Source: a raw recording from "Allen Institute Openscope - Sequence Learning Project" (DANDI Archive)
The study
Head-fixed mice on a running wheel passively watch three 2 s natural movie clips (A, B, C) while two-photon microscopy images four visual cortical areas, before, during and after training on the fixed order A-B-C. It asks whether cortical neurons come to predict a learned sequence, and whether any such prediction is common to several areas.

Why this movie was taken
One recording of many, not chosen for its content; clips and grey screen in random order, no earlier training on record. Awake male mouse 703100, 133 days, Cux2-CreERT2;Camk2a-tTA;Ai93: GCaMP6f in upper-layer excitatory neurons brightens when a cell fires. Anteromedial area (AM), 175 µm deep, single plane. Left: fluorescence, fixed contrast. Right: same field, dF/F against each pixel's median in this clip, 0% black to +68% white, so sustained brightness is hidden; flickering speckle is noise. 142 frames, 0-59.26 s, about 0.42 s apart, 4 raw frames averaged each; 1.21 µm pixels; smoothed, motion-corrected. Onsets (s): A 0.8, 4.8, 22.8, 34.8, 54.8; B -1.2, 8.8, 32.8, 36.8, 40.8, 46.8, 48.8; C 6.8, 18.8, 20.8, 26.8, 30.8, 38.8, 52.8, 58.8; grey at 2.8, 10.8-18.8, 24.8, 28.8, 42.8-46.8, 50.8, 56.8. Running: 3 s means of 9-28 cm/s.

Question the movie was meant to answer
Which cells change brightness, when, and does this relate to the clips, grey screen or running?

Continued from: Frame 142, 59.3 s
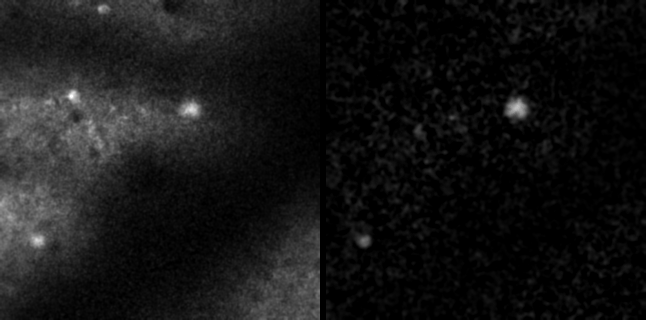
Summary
Layer 2/3 excitatory neurons in AM combine visual input with signals about movement and internal state, and GCaMP6f reports their spiking as a fast rise and slower fall. Over the minute this patch worked sparsely. Small, changing groups fired for about a second while most tissue stayed near baseline, in clips and in grey.

During each A an upper-edge cell fired early (1.7, 5.5, 23.5, 35.7, 55.5 s) and a cell in the upper vessel shadow fired around the clip's end (2.9, 7.1, 24.8, 37.0, 56.7 s). The brightest band cell burst hard enough to fill its dendrites at 9.2 s (early B) and 20.6 s (late C); a neighbour just below it did so at 19.8, 39.9 and 53.8 s, each about a second into C. In the long grey stretch (10.8-18.8 s) single cells kept firing. The far-end cell fired strongly in grey (from 3.8, 18.1, 29.4, 44.1 and 57.6 s) and at the grey-to-B switch (46.7 s), three times alongside a lower-left neuron. It was still clearing calcium at 59.3 s.

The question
Partly. The best clip links are two cells tied to A. The upper-edge cell peaked 0.7-0.9 s into all five A's, with one weak response (35.7 s) and only a faint rise elsewhere (10.9 s). The vessel-shadow cell peaked 1.9-2.3 s after all five A onsets and once in C (19.3 s). In a recording of this mouse ten days later, after A-B-C training, cells at the matching positions again fired at these times in every A checked (eight and seven), so chance is unlikely. Weaker links are the neighbour below the brightest cell (about 1 s into four of seven complete C's, one faintly, never at that strength outside C), the second soma beside it (about 0.5 s or 1.8 s into several C's, but also in B), and a cell beyond the band's end (early in most B's and some A's, never in C).

Grey links are different. About 87% of the far-end cell's summed brightening fell in grey, which filled 37% of the time, but it skipped the greys at 24.8 and 50.8 s and also rose once in B (9.2 s). The left-band neuron fired within about 0.5 s of four of seven clip-to-grey switches (2.8, 10.8, 50.8, 56.8 s). Running is not answered: only 3 s means exist, all showing movement, and none of the nine cells compared followed them clearly. In other work AM neurons include both kinds, more often less active with faster running while images play (PMC8967903).

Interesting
1. Some bursts filled dendrites (9.2, 19.8, 20.6, 53.8 s), and the branches dimmed before the soma. Backpropagating spikes and faster clearance in thin processes could explain this; local dendritic spikes could contribute. Confidence is high for the signal, moderate for the cause, since the soma exceeds the display ceiling. Faster imaging at several depths, with electrical recording from the cell, would test it.

2. The far-end cell and a lower-left neuron fired together in or around the end of grey (4.2, 47.1, 58.4 s), with threads lighting in the same places each time. They may form an ensemble driven by arousal, running or the lack of images. Confidence is low to moderate: there are three episodes, and each cell also fired without the other. The fine structure of most other tissue did not change, so a focus shift is unlikely. Pupil and running traces, a motion-only structural marker and many more grey periods would test it.

3. The left-band neuron switched on at several clip endings (2.9, 10.9, 50.9, 57.2 s), after both A and B. It may signal image offset or contrast loss. Confidence is low: it missed three other endings and fired once early in B (41.2 s), and a probable match ten days later followed only one of four such endings. Varying clip duration and ending clips on a matched static image would test it.

